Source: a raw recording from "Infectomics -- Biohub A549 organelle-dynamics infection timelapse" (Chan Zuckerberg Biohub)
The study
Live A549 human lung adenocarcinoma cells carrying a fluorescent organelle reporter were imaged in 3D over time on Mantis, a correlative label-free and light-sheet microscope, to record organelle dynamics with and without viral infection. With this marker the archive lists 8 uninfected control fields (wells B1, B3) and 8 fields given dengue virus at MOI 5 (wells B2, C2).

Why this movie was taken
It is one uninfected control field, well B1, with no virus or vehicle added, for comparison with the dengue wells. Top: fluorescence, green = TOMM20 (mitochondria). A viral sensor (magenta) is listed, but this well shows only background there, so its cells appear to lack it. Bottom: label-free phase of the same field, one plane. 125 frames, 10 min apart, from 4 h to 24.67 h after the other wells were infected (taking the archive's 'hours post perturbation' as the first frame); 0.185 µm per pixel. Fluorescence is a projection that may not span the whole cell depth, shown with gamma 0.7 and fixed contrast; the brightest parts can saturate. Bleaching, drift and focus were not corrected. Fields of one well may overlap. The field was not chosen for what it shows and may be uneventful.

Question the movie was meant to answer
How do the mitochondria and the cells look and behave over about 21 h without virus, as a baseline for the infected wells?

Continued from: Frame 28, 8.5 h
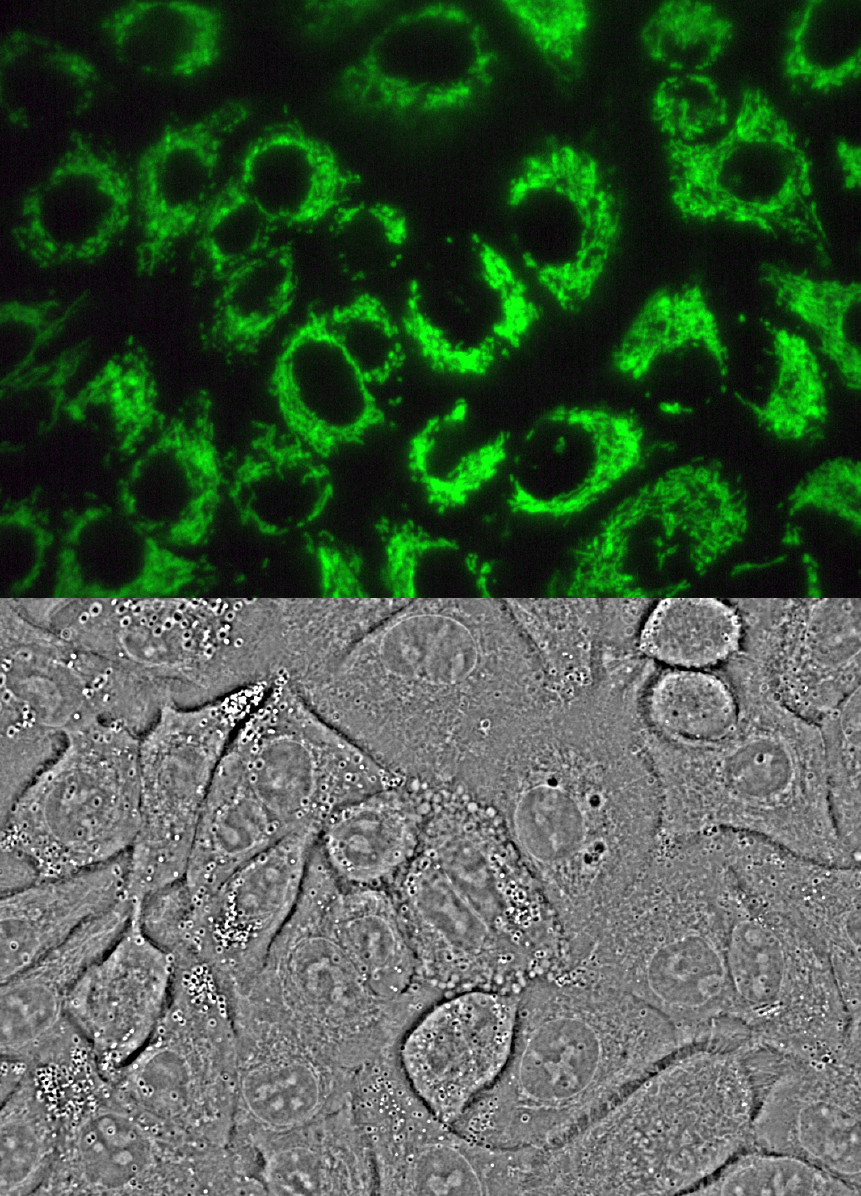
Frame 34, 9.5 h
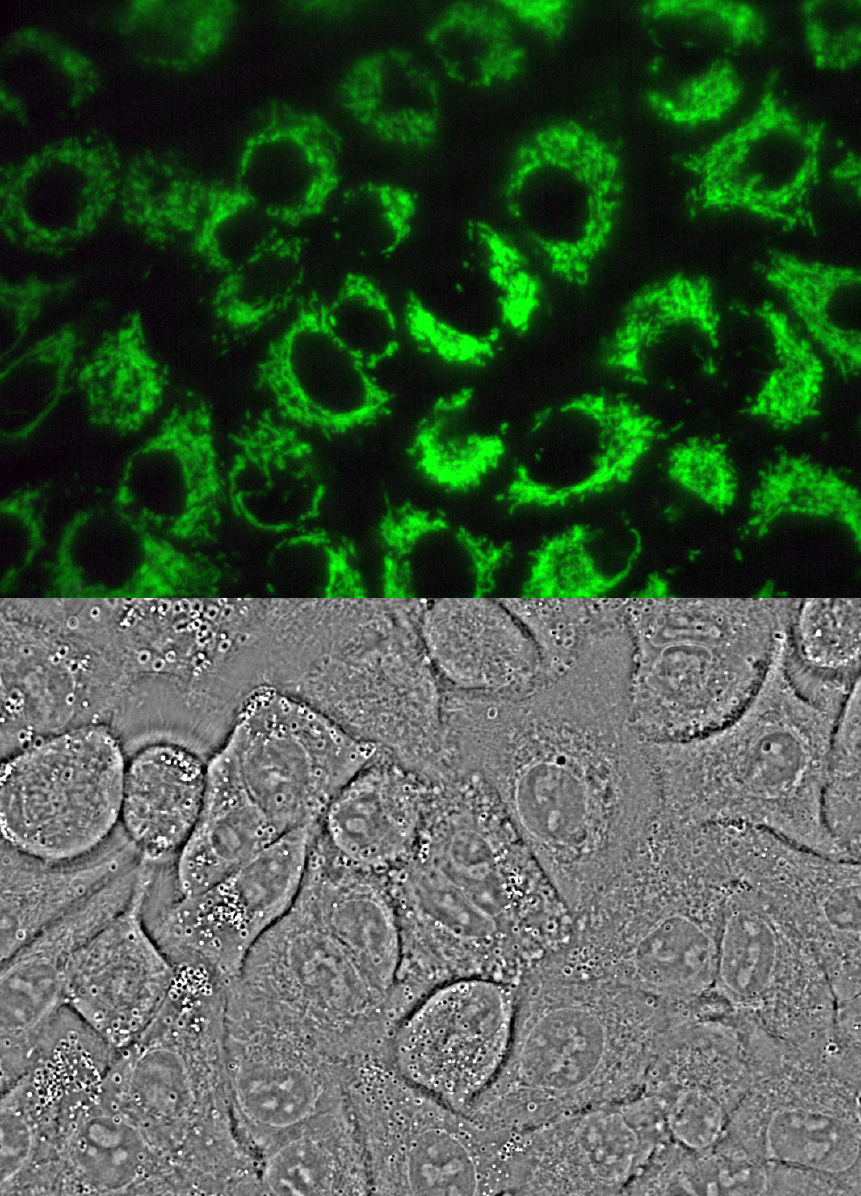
The sheet keeps dividing, and the large lower-right cell confirms the suspected mitotic entry. By 8.7 h its edges have pulled in and its mitochondria are short, scattered pieces; a dark bar, probably the metaphase plate, crosses it at 8.8 h, and two daughters stand apart at 9.0 h. By 9.2–9.5 h they are flattening, and their mitochondria pass from scattered pieces to asymmetric caps and loops around re-formed nuclei, suggesting that interphase organisation returns within about half an hour.

The broad cell at the top centre also divides: its nuclear outline is lost at 9.0 h, it is spherical with retraction fibres at 9.2 h, cleaving with a blebbing cortex at 9.3 h, and already two flattening daughters at 9.5 h. The upper-right daughters have respread.

Two neighbours on the left round up by 9.5 h. The smaller one's mitochondria disperse, favouring mitosis; the larger one keeps its mitochondrial ring, so its fate is open. The central cell's U narrows and parts again, so its two masses join only loosely.

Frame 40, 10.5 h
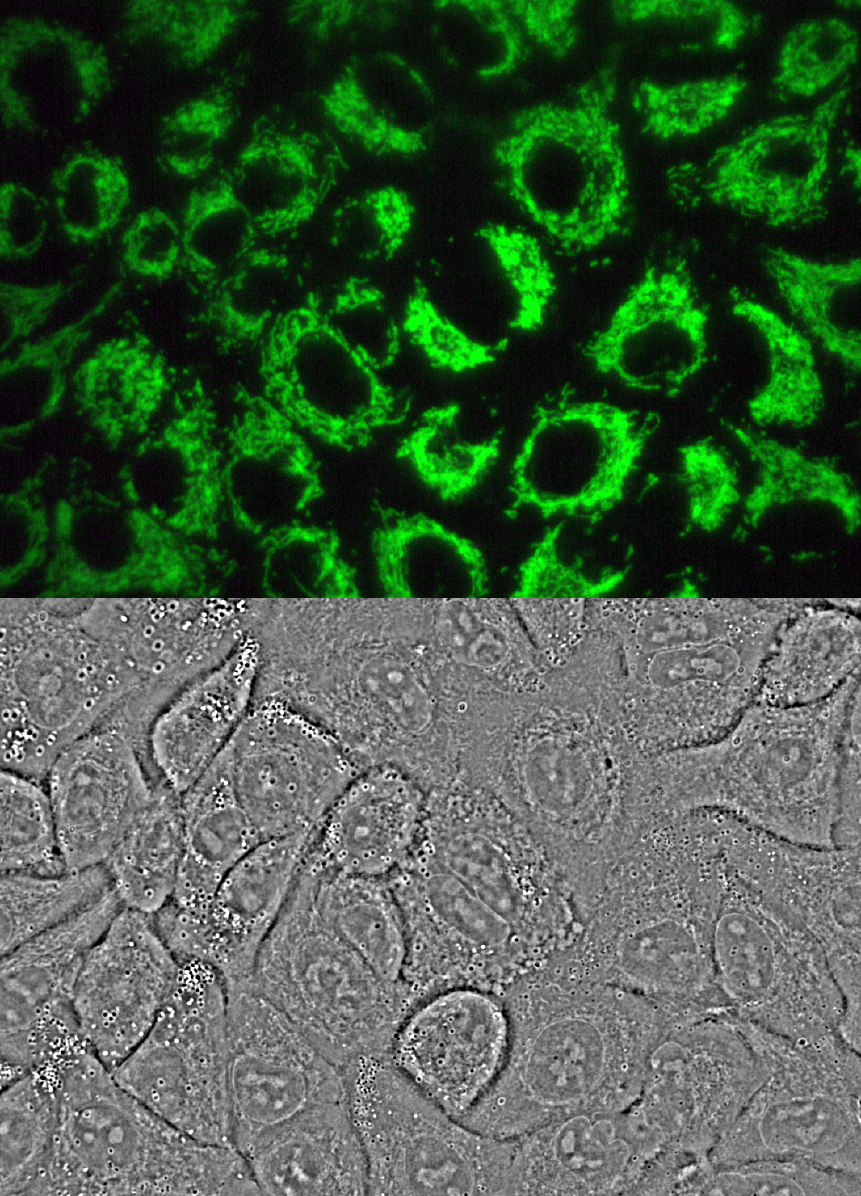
Both rounded neighbours on the left divide, so the larger cell's mitochondrial ring did not argue against mitosis; its organelles were probably excluded from a central spindle. The smaller cell is cleaving at 9.7 h while the larger is still spherical, and by 9.8 h four compact daughters are present. They then flatten more gradually, and nucleoli reappear in some by 10.5 h. Their mitochondria settle into small rings around the nuclei. One daughter of the smaller cell stretches into a spindle along its granular neighbours, probably by adhesion and protrusion into free space.

The daughters of the top-centre division finish flattening, and one gathers its mitochondria into a one-sided crescent with a thin arc around the nucleus. Right of the central pair, an interphase cell changes too: tubules extend from its open cap around the exposed side of the nucleus from about 9.8 h, completing a loop, probably by microtubule transport.

The central cell's two masses stay distinct, and the compact cell below remains contracted without dividing, so its shape is unlikely to reflect mitosis.

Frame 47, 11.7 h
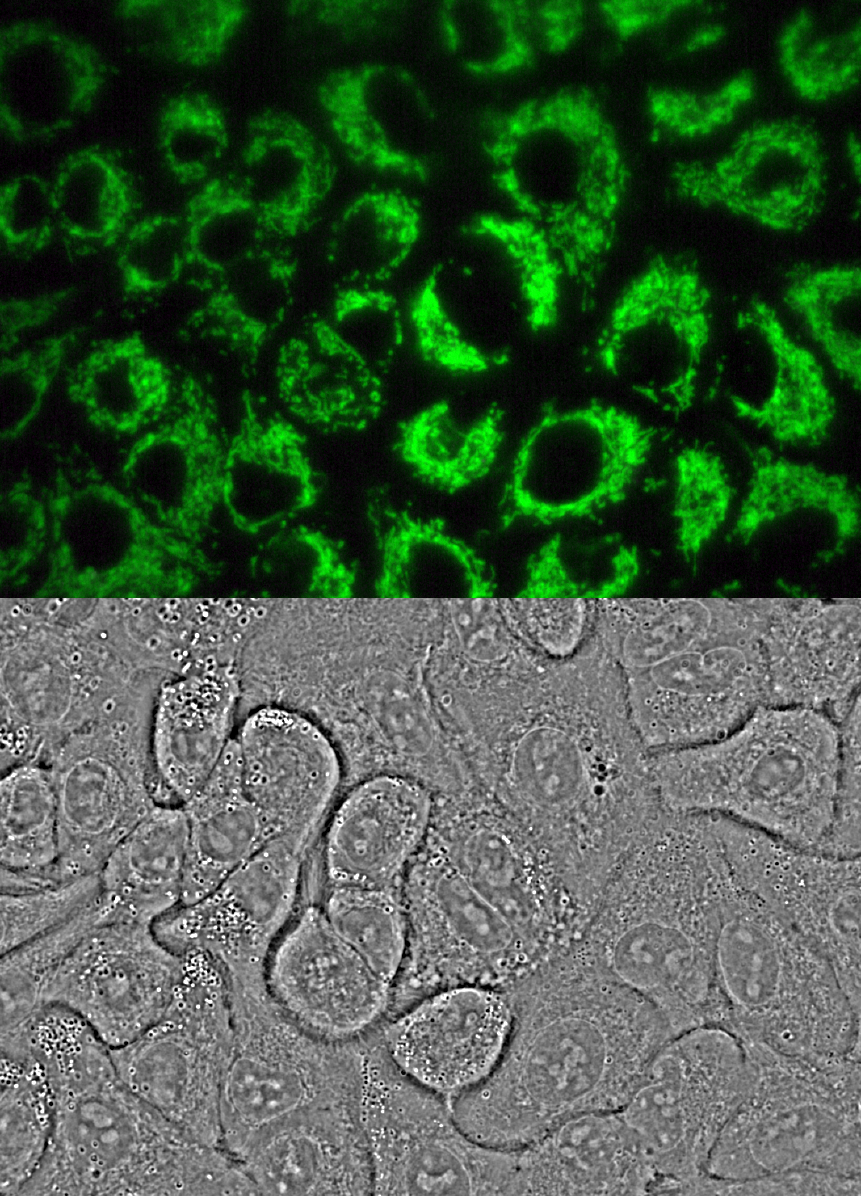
The cell left of the central granular pair is probably entering mitosis. It is still flat at 11.3 h, with long tubules around its nucleus; by 11.5 h its mitochondria shift to one side, and by 11.7 h it has pulled into a thick-edged teardrop with no clear nuclear outline. Short mitochondrial pieces now lie scattered across the former nuclear area, the pattern that preceded earlier divisions, although no chromosomes or cleavage are visible yet.

Its granular neighbours above also draw in and smooth their margins, widening a bare gap, but they keep their nuclei, so this is probably edge retraction in interphase cells. The large cell above the central pair instead extends tubules toward that pair from about 11.0 h, probably by microtubule transport.

A granular cell on the left flattens, and its mitochondrial disc opens into a ring. The central pair shows two closely apposed nuclei flanked by its separate mitochondrial masses, which fits either a binucleate cell or two tightly joined cells. The compact cell below remains contracted.

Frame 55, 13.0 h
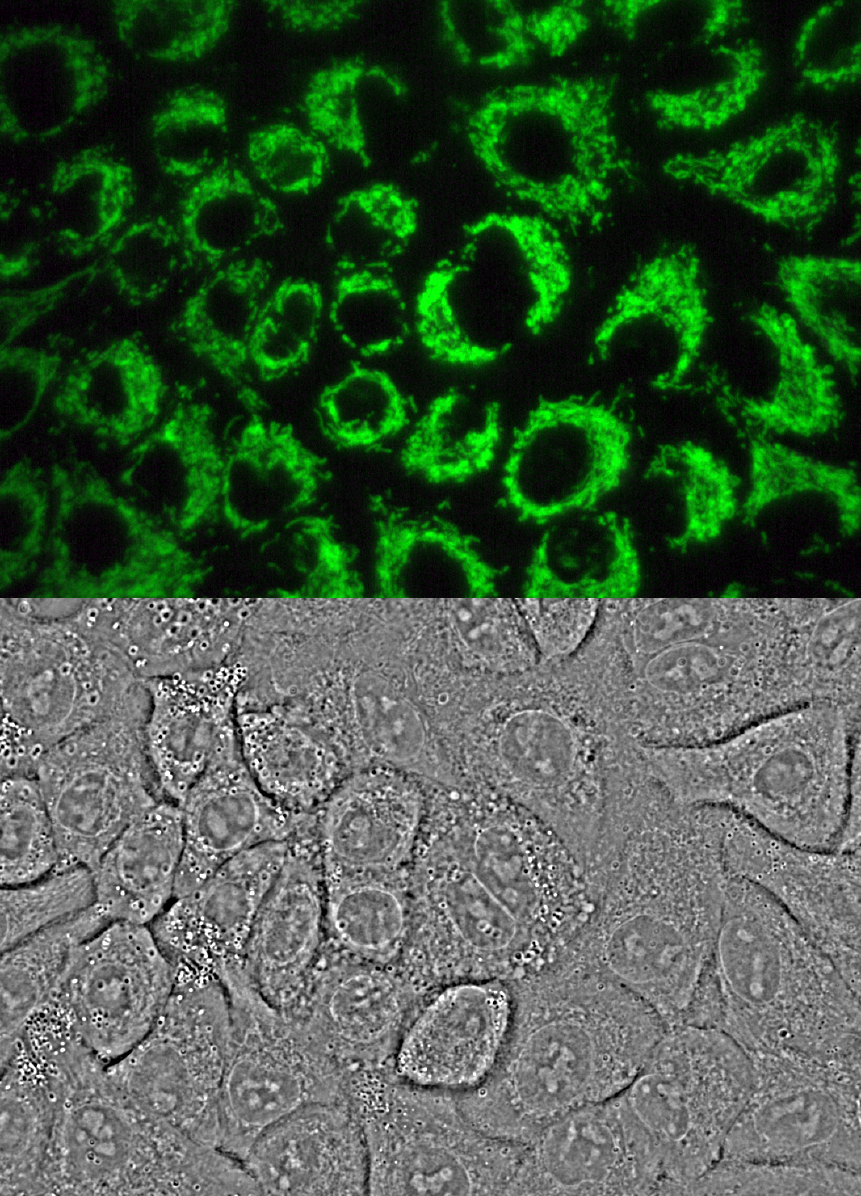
The cell left of the central pair completes mitosis, confirming the suspected entry. It is nearly spherical with scattered mitochondrial fragments at 11.8 h and has two daughters by 12.2 h. Threadlike mitochondria already show in one daughter at 12.3 h, and both form perinuclear rings by 12.5–13.0 h as they flatten and nucleoli return. This fits mitotic fission giving way to fusion, although individual fusion events are not resolved.

The granular cell above them contracts further, becoming small and blebbed at 12.2 h with compacted mitochondria, then respreads with a clear nucleus and no visible sister. This was probably reversible actomyosin contraction rather than division or death. The spreading cells largely close the gap between them.

In the central pair, the mitochondrial masses lengthen around the two nuclei until their upper tips nearly meet, probably by microtubule transport. Their shared arrangement favours one binucleate cell without proving it. The compact cell below remains contracted.

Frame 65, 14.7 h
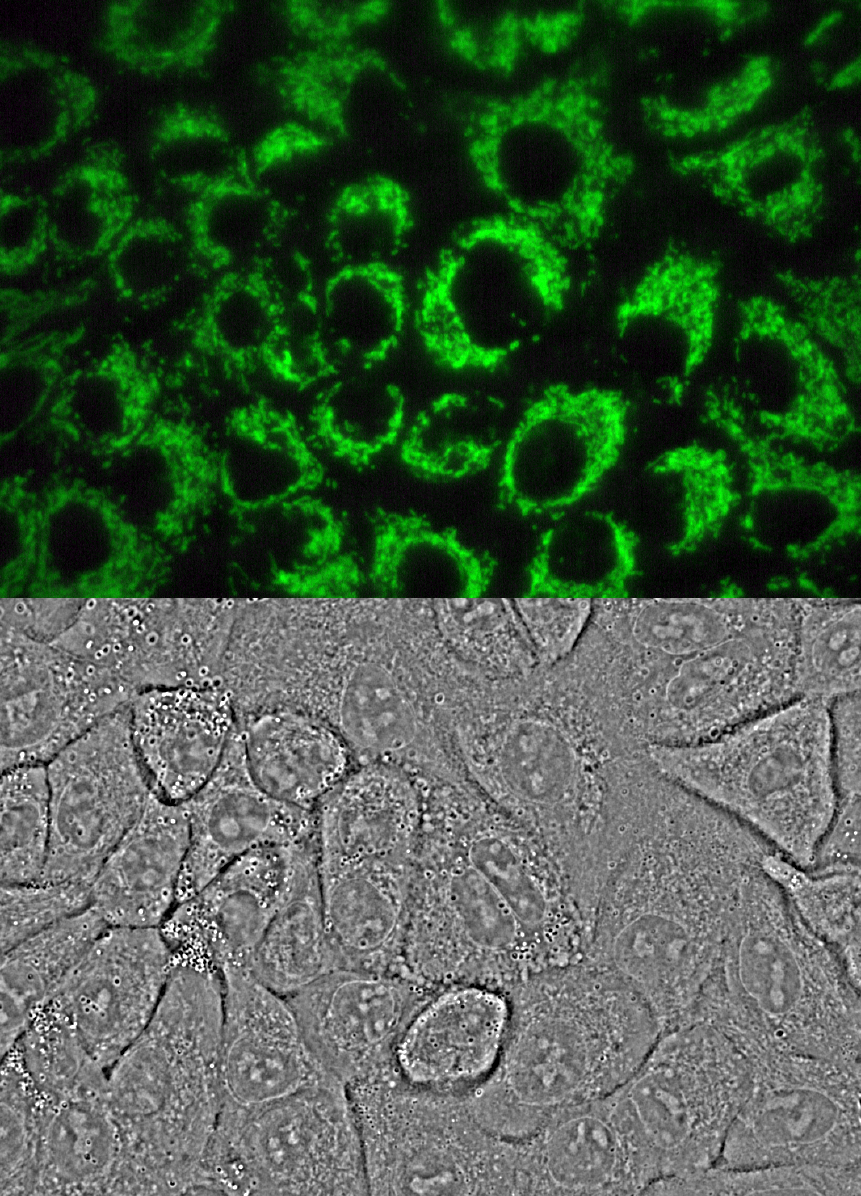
No cell visibly divides in this interval; most are reshaping in interphase. In the central granular cell the two mitochondrial masses join: their tips meet above the paired nuclei from about 13.8 h, and by 14.7 h one continuous arc encloses both, open only at the lower right. This strengthens the case for one binucleate cell sharing a cytoplasm, though membrane continuity is not resolved.

The small cells left of and below it, including recent daughters, keep flattening. One mitochondrial ring widens, while the lower one opens into a U from about 14.2 h, probably as microtubules and nuclear position shift.

The two granular cells above draw in again and thicken their edges, and the right one's ring shifts to a one-sided cap, consistent with another reversible contraction.

At the right edge, a cell below the now triangular cell pulls in its margin by 14.7 h and its mitochondria dim and blur. Mitotic rounding or simple retraction could explain this. The compact cell stays contracted, its mitochondria spreading into a sparser loop.

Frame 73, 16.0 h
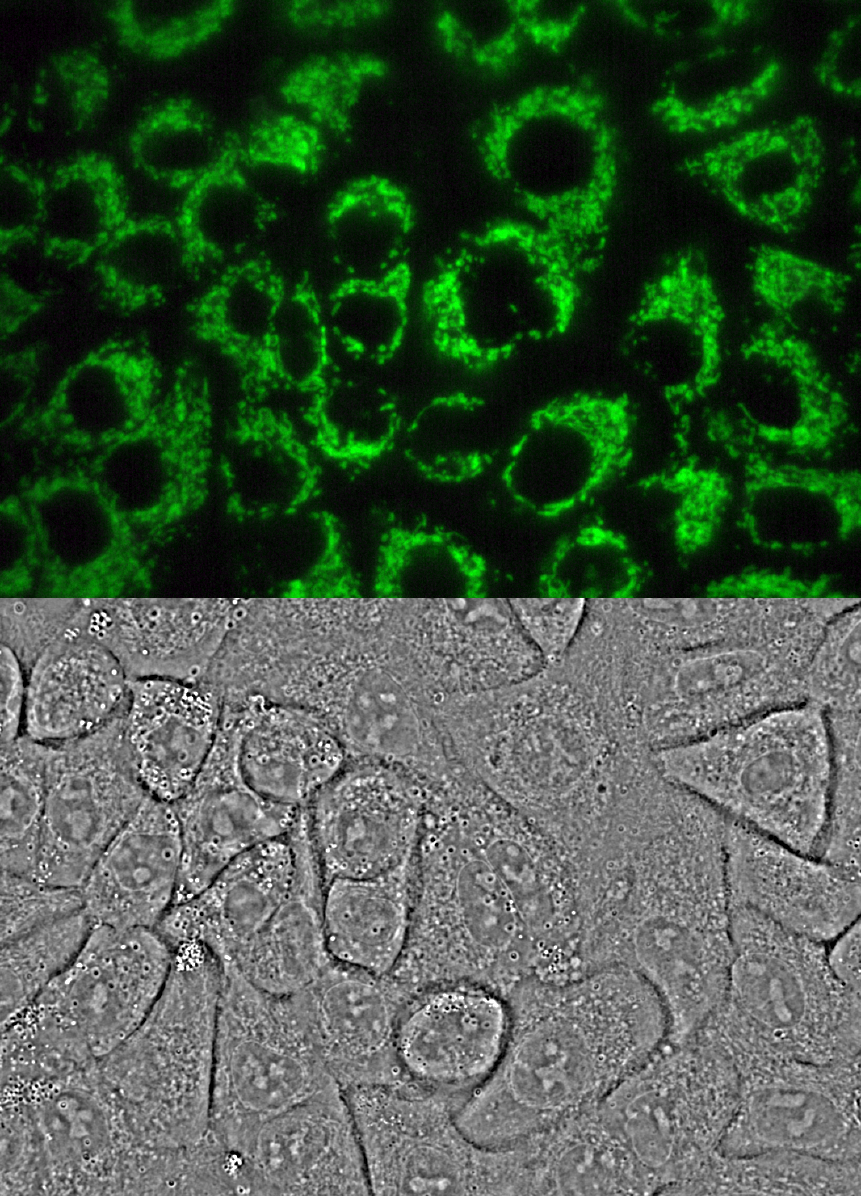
The cell at the upper-left edge divides, so proliferation resumes after the quiet interval before. It is a smooth sphere by 15.2 h, with dim, punctate mitochondria, and by 15.5 h two rounded bodies lie side by side, one partly outside the field. By 16.0 h the fuller daughter is flattening, its mitochondria still scattered.

The right-edge cell that had pulled in respreads below the triangular cell by about 15.2 h, and its mitochondria return to view. Division is unproven: a rounded neighbour at the edge at 14.8 h could be its sister.

The two small cells left of the central granular cell instead contract, and by 15.8 h they have thick borders and a clear boundary between them, probably through cortical actomyosin tension. The central mitochondrial arc becomes looser and patchier around its paired nuclei. The compact cell remains contracted, but its mitochondria thin to broken arcs around a wide clear centre; relocation outside the projected depth could contribute.

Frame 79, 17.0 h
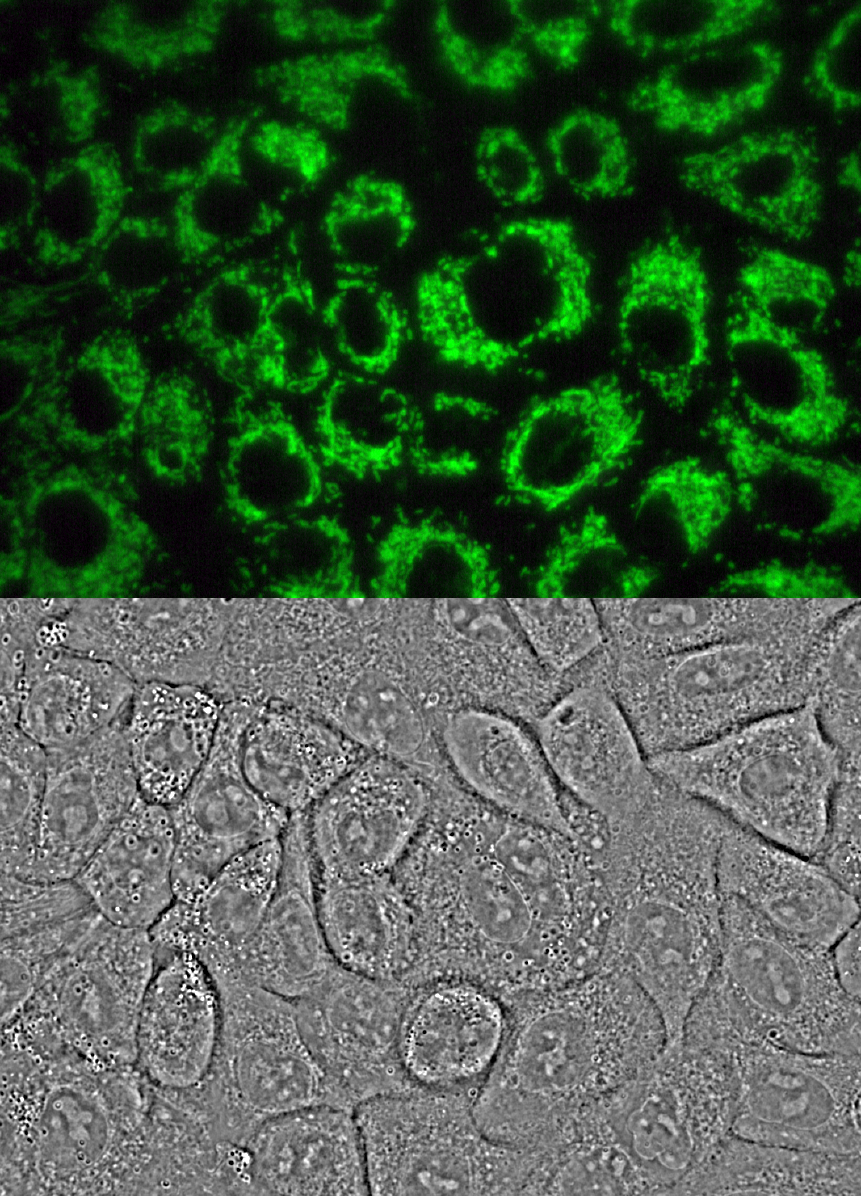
Two more cells enter division almost together, so the uninfected sheet is still proliferating. The large cell above the central binucleate cell pulls its margins in by 16.2 h, is round by 16.3 h and cleaves with a blebbing cortex at 16.7 h. Its broad mitochondrial ring breaks into scattered short pieces while it is round, then both daughters form small rings around their nuclear regions by 16.8–17.0 h as they flatten. Nuclear exclusion of mitochondria therefore returns within about 20 minutes of cleavage.

A cell at the lower left rounds on the same schedule and shows two bodies at 16.7 h. One daughter is now a granular oval with scattered mitochondria; the other is hard to separate from its flat neighbour, where it probably respread.

The upper-left daughter has flattened, and the small pair left of the binucleate cell relaxes its thick borders, so that contraction was reversible. The binucleate cell's mitochondria again thicken into two flanking masses, thinly linked above its nuclei. The compact cell stays contracted, with only broken mitochondrial arcs.

